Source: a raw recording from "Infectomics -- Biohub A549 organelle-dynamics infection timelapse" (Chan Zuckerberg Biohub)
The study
Live human lung adenocarcinoma cells (A549) carrying fluorescent reporters are filmed in 3D on Mantis, a combined label-free and light-sheet microscope, to follow organelles during infection. With this marker the archive has 45 dengue fields (MOI 5, five wells) and 9 uninfected fields (one well).

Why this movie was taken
It is one dengue field, well B2, of that collection, not chosen for what it shows. Left panel: light-sheet fluorescence, green = TOMM20 (mitochondria), magenta = pAL40 (viral infection reporter). The record does not describe pAL40's design; from general knowledge, flavivirus sensors of this kind are anchored in the endoplasmic reticulum and move into the nucleus once cut by the viral protease. Right panel: label-free phase, same field, one plane. 67 frames, 30 min apart, from 4 to 37 h after infection (taking the archive's 'hours post perturbation' as the first frame); 0.227 µm per pixel. Virus was added before filming. Fluorescence is a projection that may not span the cells' whole depth, shown with gamma 0.7 and fixed contrast; the brightest parts can saturate. No correction for bleaching, drift or focus. Fields of one well can overlap.

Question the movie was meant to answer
What happens over time to the reporter signal, the mitochondria and the cells after exposure to dengue virus, compared with uninfected cells?

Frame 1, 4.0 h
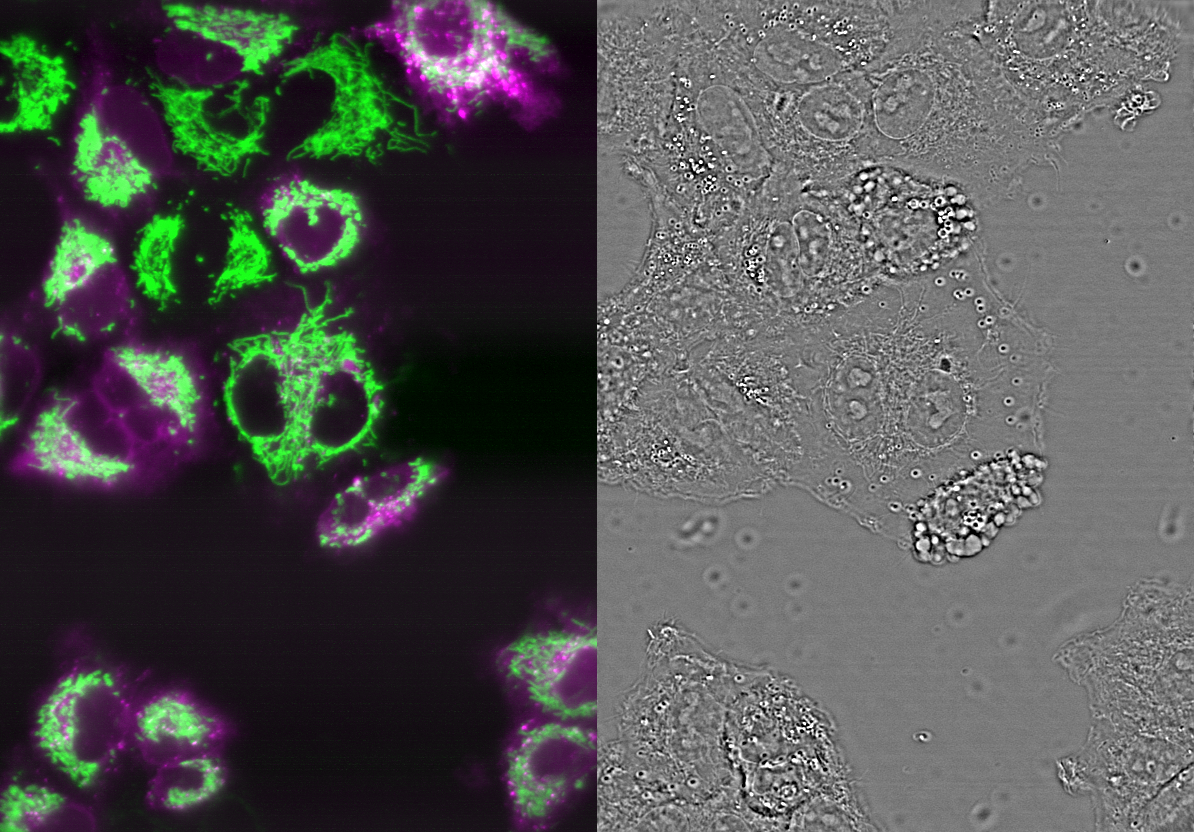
These A549 lung epithelial cells grow as flat islands with thin lamellipodia spreading over the bare substrate. TOMM20, a receptor of the outer mitochondrial membrane's import machinery, outlines the mitochondria, whose balance of fusion and fission sets whether they form long tubules or short pieces. Dengue enters by endocytosis, translates its genome at the ER and replicates on remodelled ER membranes. If pAL40 is an ER-anchored sensor of the usual kind, viral protease would free it to enter the nucleus, so nuclear accumulation is the change to look for.

At 4 h most cells look healthy: they are spread, with intact nuclei and nucleoli, and tubular mitochondria cluster around or beside the nucleus. In the large cell that appears binucleate, the network wraps both nuclei and sends long tubules outward. pAL40 varies greatly from cell to cell, probably reflecting uneven expression. It is mostly cytoplasmic, in places granular, but several nuclei already carry a faint haze, so each cell needs its own baseline. Two compact cells are covered in blebs or vesicles, and their mitochondria look shorter or thicker. Dengue proteins usually build up later than this, so these cells were probably stressed for another reason. Infection is not yet evident.

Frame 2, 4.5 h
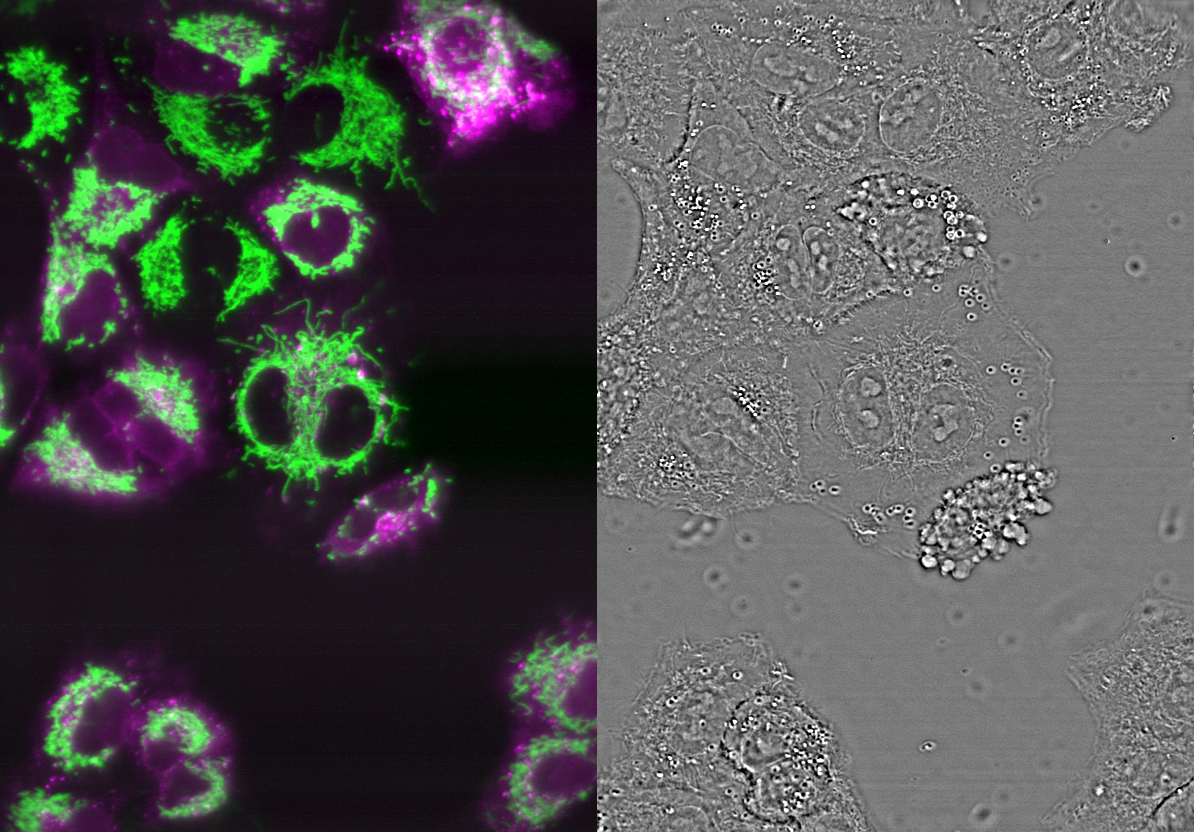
The cells are remodelling their mitochondria without any sign yet of the reporter being switched by infection. In the large binucleate cell, the TOMM20 network still encloses both nuclei, but its outer tubules have taken up new positions and several long ones now reach into the surrounding cytoplasm. Mitochondria are normally carried along microtubules by motors while fusing and dividing, which would produce this within half an hour; frames this far apart cannot separate transport from fusion. The tubules remain long, so there is no general fragmentation.

pAL40 shows no clear nuclear gain. The binucleate cell's nuclei stay dark while a few bright puncta lie beside one of them, perhaps ER clumps or lysosomes. In the neighbouring pair, pAL40 also traces thin lines at the nuclear borders, fitting a membrane-anchored sensor. The two blebbed cells remain attached and their blebs have rearranged, so they are stressed but not visibly lysed.

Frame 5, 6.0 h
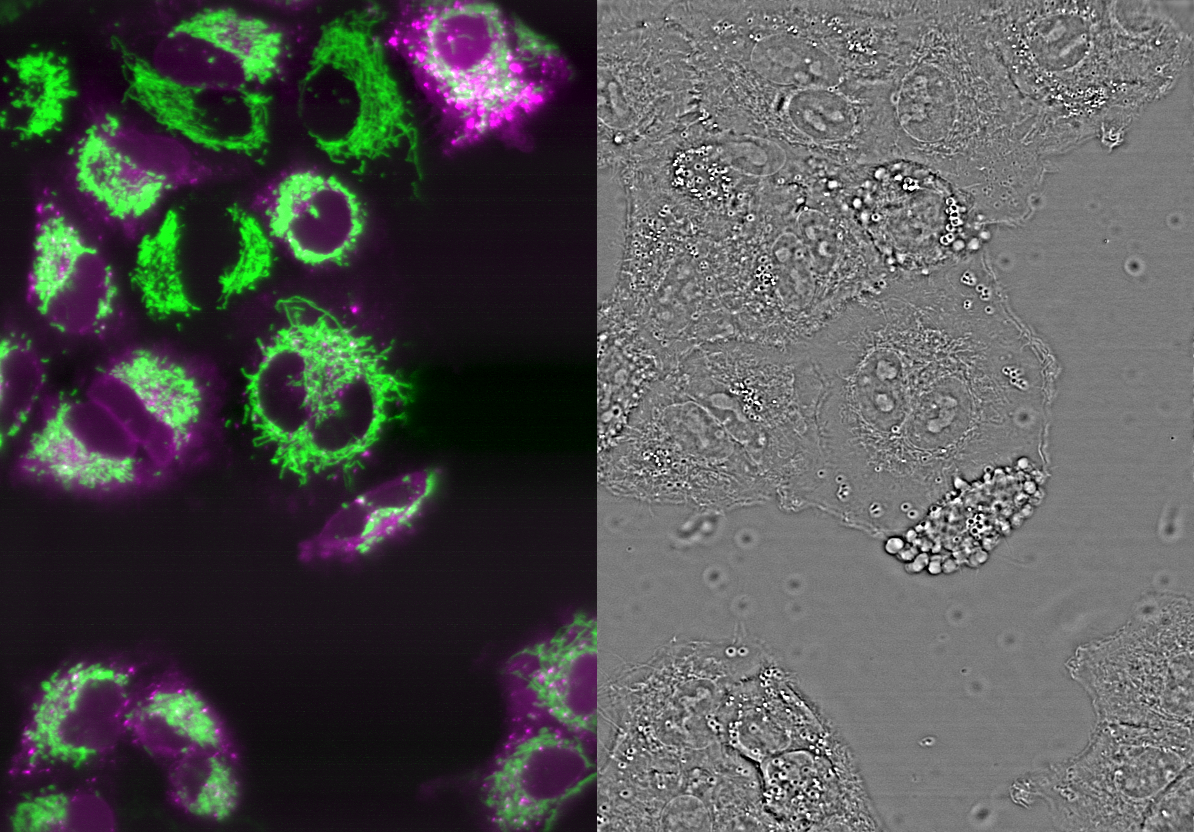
The cells are repositioning their mitochondria as they change shape, still with no convincing reporter switch. At the island's left edge, two cells' TOMM20 networks, which ran together at 4.5 h, part by 5 h, and the upper cell's mitochondria then gather into a crescent beside its nucleus. The cells were probably only overlapping, so this need not mean that a shared network was cut. In two cells farther up the island, mitochondria line up as long, parallel tubules, probably along microtubules as the cells stretch. The binucleate cell draws in most of its radiating tubules, leaving a looped bundle on one side; its network stays tubular.

The blebbed cells are still holding on: one keeps a compact TOMM20 ring around its nucleus, while the other's scattered pieces gather along one side. pAL40 haze looks clearer in some nuclei, including that of the brightest cell, but no nucleus clearly outshines its cytoplasm, and shape or focal depth could explain this. The binucleate cell's nuclei stay dark.

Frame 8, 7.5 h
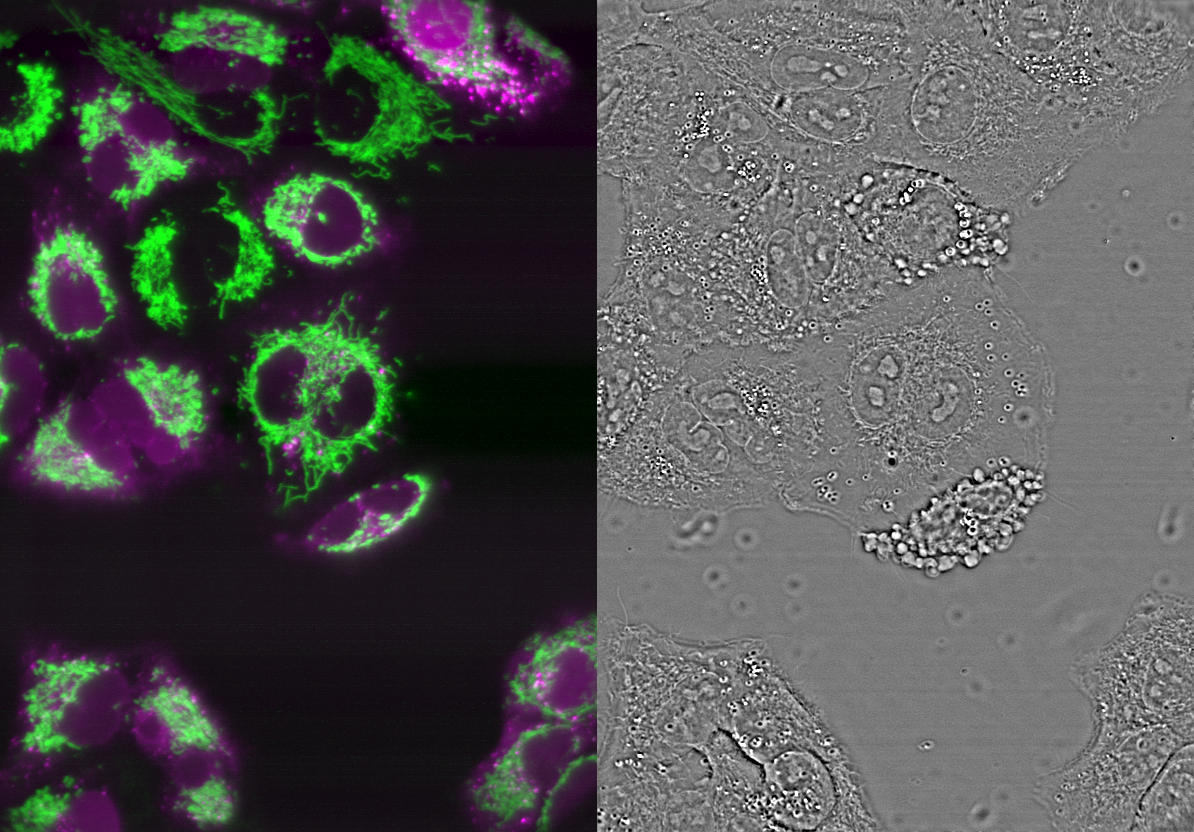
The cells are making their first shift of pAL40 into nuclei. In the brightest cell, at the island's upper edge, the nucleus gains signal stepwise until it rivals or exceeds much of its cytoplasm, although bright perinuclear patches and peripheral puncta remain. In the neighbouring pair, nuclear signal has risen by about half or more since 4 h while the cytoplasm around it has dropped, and the lines at the nuclear borders become less distinct. Even the binucleate cell's nuclei carry about twice their 4 h signal, though they remain darker than the cytoplasm between them. Gain in nuclei with loss from cytoplasm is what cutting a membrane-anchored sensor would give. A similar ER-anchored dengue reporter began moving at about 8 h in other cells [PMC9640912], so the timing is plausible; cell shape or focal depth could still contribute, and a lasting rise is needed.

Mitochondria in these cells show no collapse. One upper cell stretches its tubules into a long parallel bundle, its neighbour sends tubules toward the island's free edge, and the binucleate cell extends them again, reversing its earlier retraction. This reads as ordinary transport and spreading. The lower blebbed cell's mitochondria now line both sides of its nucleus, so it is still remodelling rather than dying.

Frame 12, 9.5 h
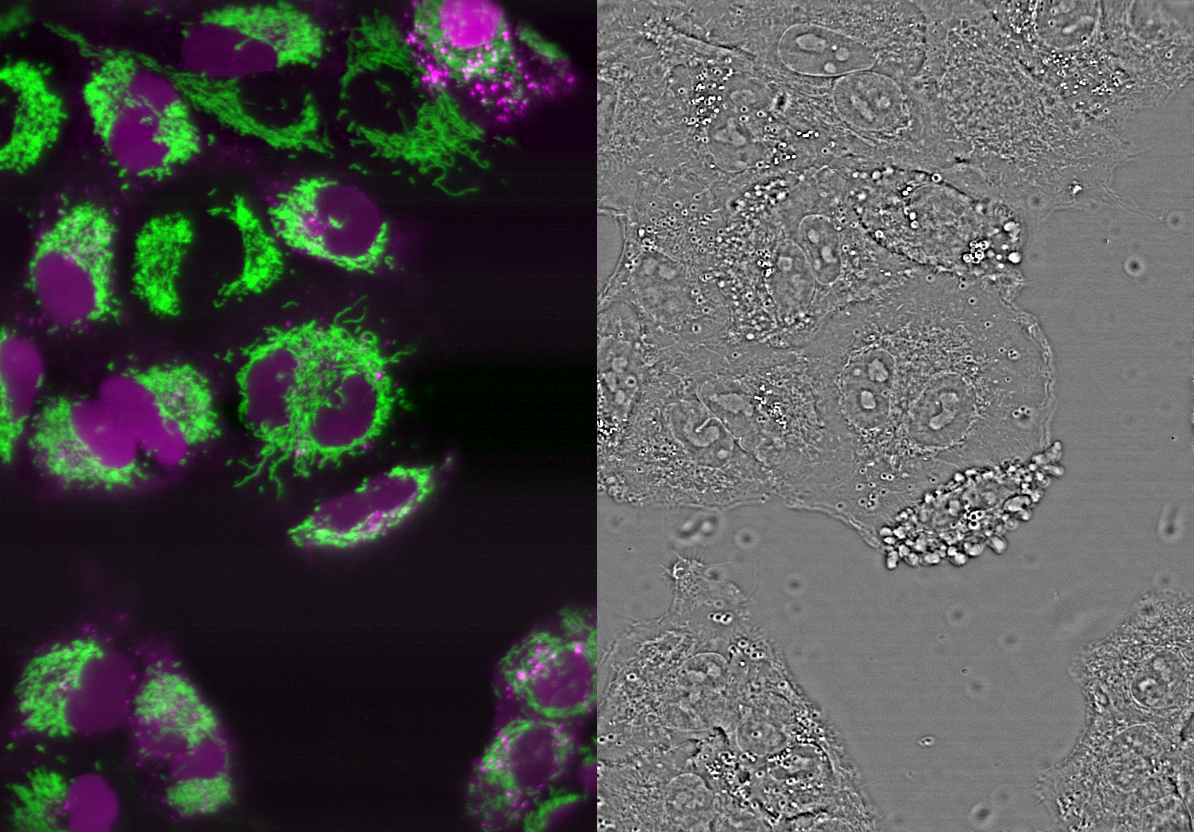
PAL40 is now moving into nuclei in many cells, so the shift suspected at 7.5 h has lasted and spread. In the neighbouring pair, nuclei brighten steadily until they outshine their cytoplasm, and lines at their borders fade. Two cells along the island's left side follow. The brightest cell loses diffuse cytoplasmic signal as its nucleus fills, leaving puncta that may be trapped or degraded reporter. This loss alongside gain suggests relocation, as expected if viral protease frees an ER-anchored sensor. Even the binucleate cell's nuclei reach three to four times their 4 h signal and now exceed the cytoplasm between them. Near-synchrony fits many cells infected together at MOI 5. A similar ER-anchored dengue reporter began to move at about 8 h and stayed put in mock-infected cells [PMC9640912], and uninfected cells in this experiment still hold pAL40 in the cytoplasm at this hour, so a general rise is unlikely. The cell with two mitochondrial crescents shows almost no reporter, so its dark nuclei say nothing about infection.

Mitochondria remain largely tubular, so reporter relocation precedes any obvious fragmentation. The upper blebbed cell flattens, loses many blebs and opens its mitochondrial ring, suggesting partial recovery; the lower one still blebs.

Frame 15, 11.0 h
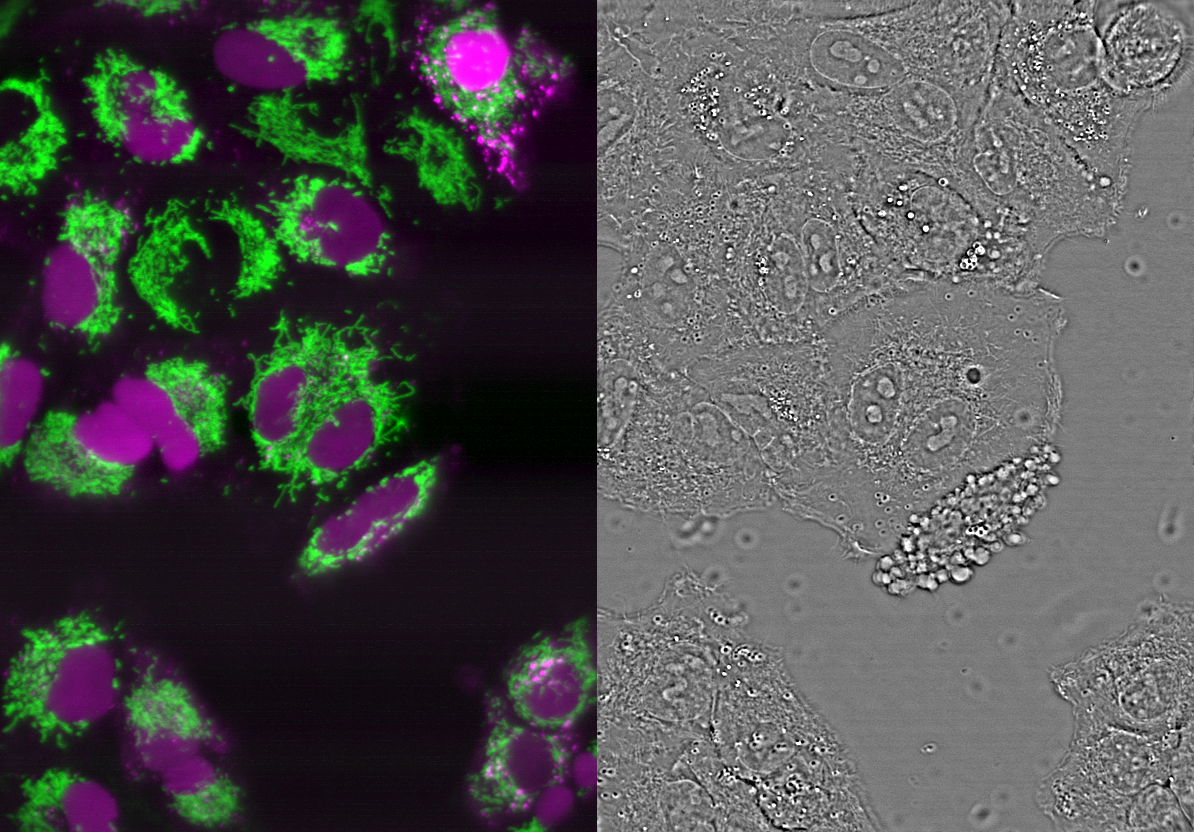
The cells keep moving pAL40 into their nuclei, now including those that lagged. Both nuclei of the binucleate cell gain signal steadily, nearly doubling since 9.5 h, and stand out against a nearly empty cytoplasm. The lower blebbed cell's nucleus fills evenly as its cytoplasmic patches thin. Continued reporter cleavage would explain both changes; uninfected cells of the same age show neither. One cell in the lower-right group keeps bright perinuclear patches, so the shift is not uniform.

Near the brightest cell, a reporter-poor neighbour probably divides: at 10 h it is rounded and blebbing, with its spread TOMM20 network split into two compact clusters, and by 10.5–11 h these open again as the apparent daughters flatten. With so little reporter, its infection status is unknown. Another cell beside the brightest one is round at 11 h; it could be in mitosis or dying.

Mitochondria stay largely tubular, and the binucleate cell still extends long ones, so reporter relocation has not yet brought general fragmentation.

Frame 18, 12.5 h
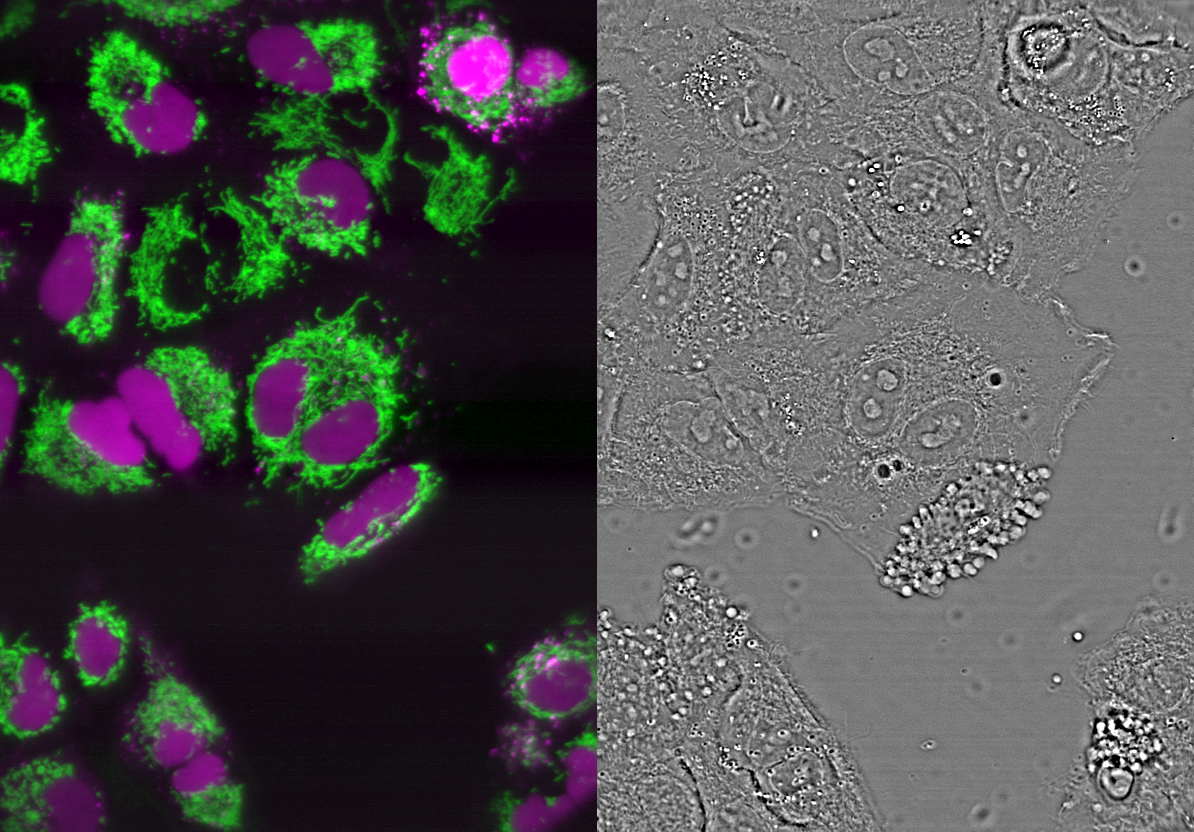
One cell in the lower-left group divides, and its behaviour says something about the freed reporter. Its pAL40-filled nucleus is intact at 11.5 h. By 12 h the cell has become two blebbing, rounded masses with sparse TOMM20 clusters and no bright nucleus, and by 12.5 h pAL40 again fills both daughter nuclei. The nuclear pool probably spilled out when the envelope broke down, then was re-imported, as expected of a soluble fragment carrying a nuclear import signal. If this shift reports infection, infected cells can still divide at this stage.

In the lower-right group, another cell with a TOMM20 ring around its nucleus shrinks abruptly by 12 h into a blebbed clump. It stays so at 12.5 h, with only dim, scattered TOMM20 and pAL40, which suggests apoptosis; one death cannot be assigned to dengue.

Beside the brightest cell, a flattened cell now has a reporter-filled nucleus; if it is the one that was round at 11 h, that rounding was not death. Elsewhere nuclei stay filled and mitochondria stay tubular.

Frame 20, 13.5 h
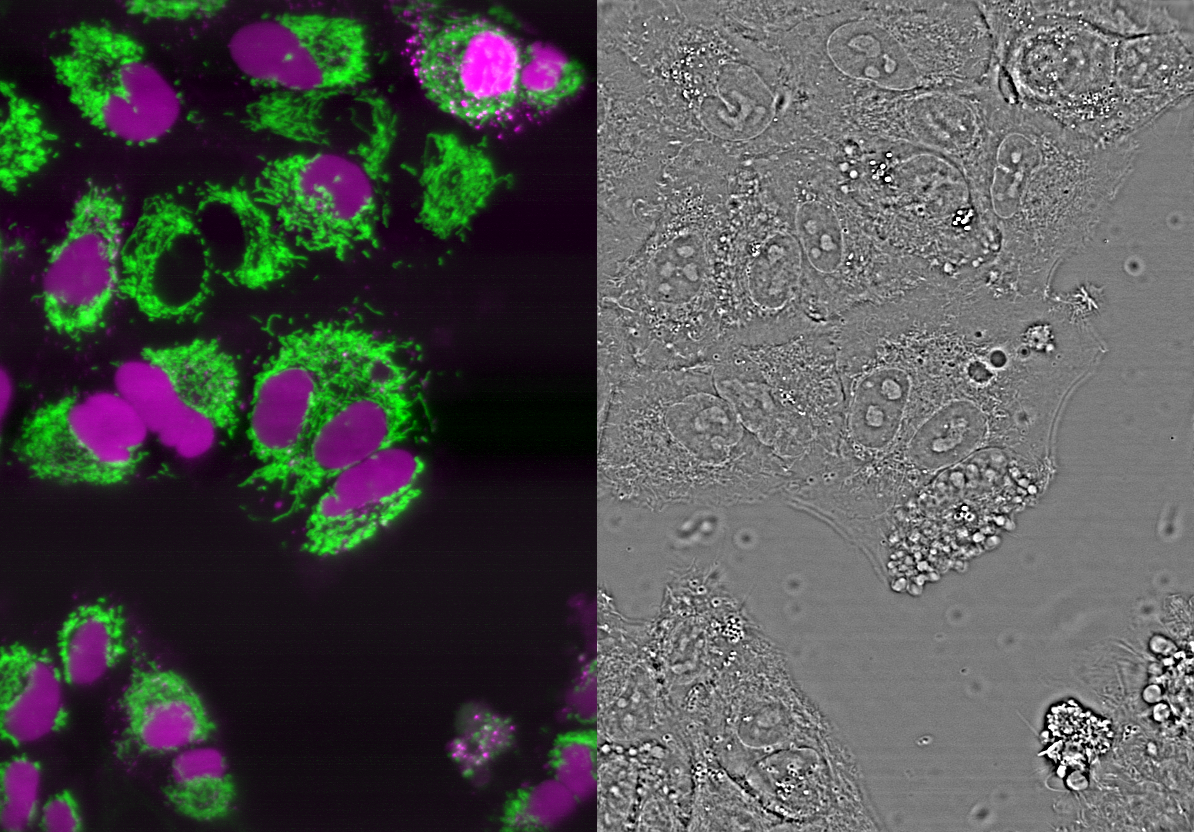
A second cell in the lower-left group divides while its reporter is already nuclear. Its pAL40-filled nucleus is intact at 12.5 h; at 13 h the cell is rounded with no bright nucleus, and by 13.5 h two small pAL40-filled nuclei sit there, each with its own TOMM20 patch. This repeats the earlier loss and refilling, strengthening the idea of a soluble, import-competent fragment.

The binucleate cell inflates a vacuole, large enough at 13 h to push its mitochondria aside; by 13.5 h it has shrunk or split and the network closes around it. Fast swelling and shrinkage suggest macropinocytosis or endosome fusion, not a known dengue effect.

The shrunken clump loses more TOMM20 and keeps only pAL40 puncta, supporting death. Its neighbour abruptly retracts by 13.5 h, blebbing and leaving thin fibres; mitosis or death both fit. Elsewhere, mitochondria remain tubular and reporter-poor nuclei stay dark.

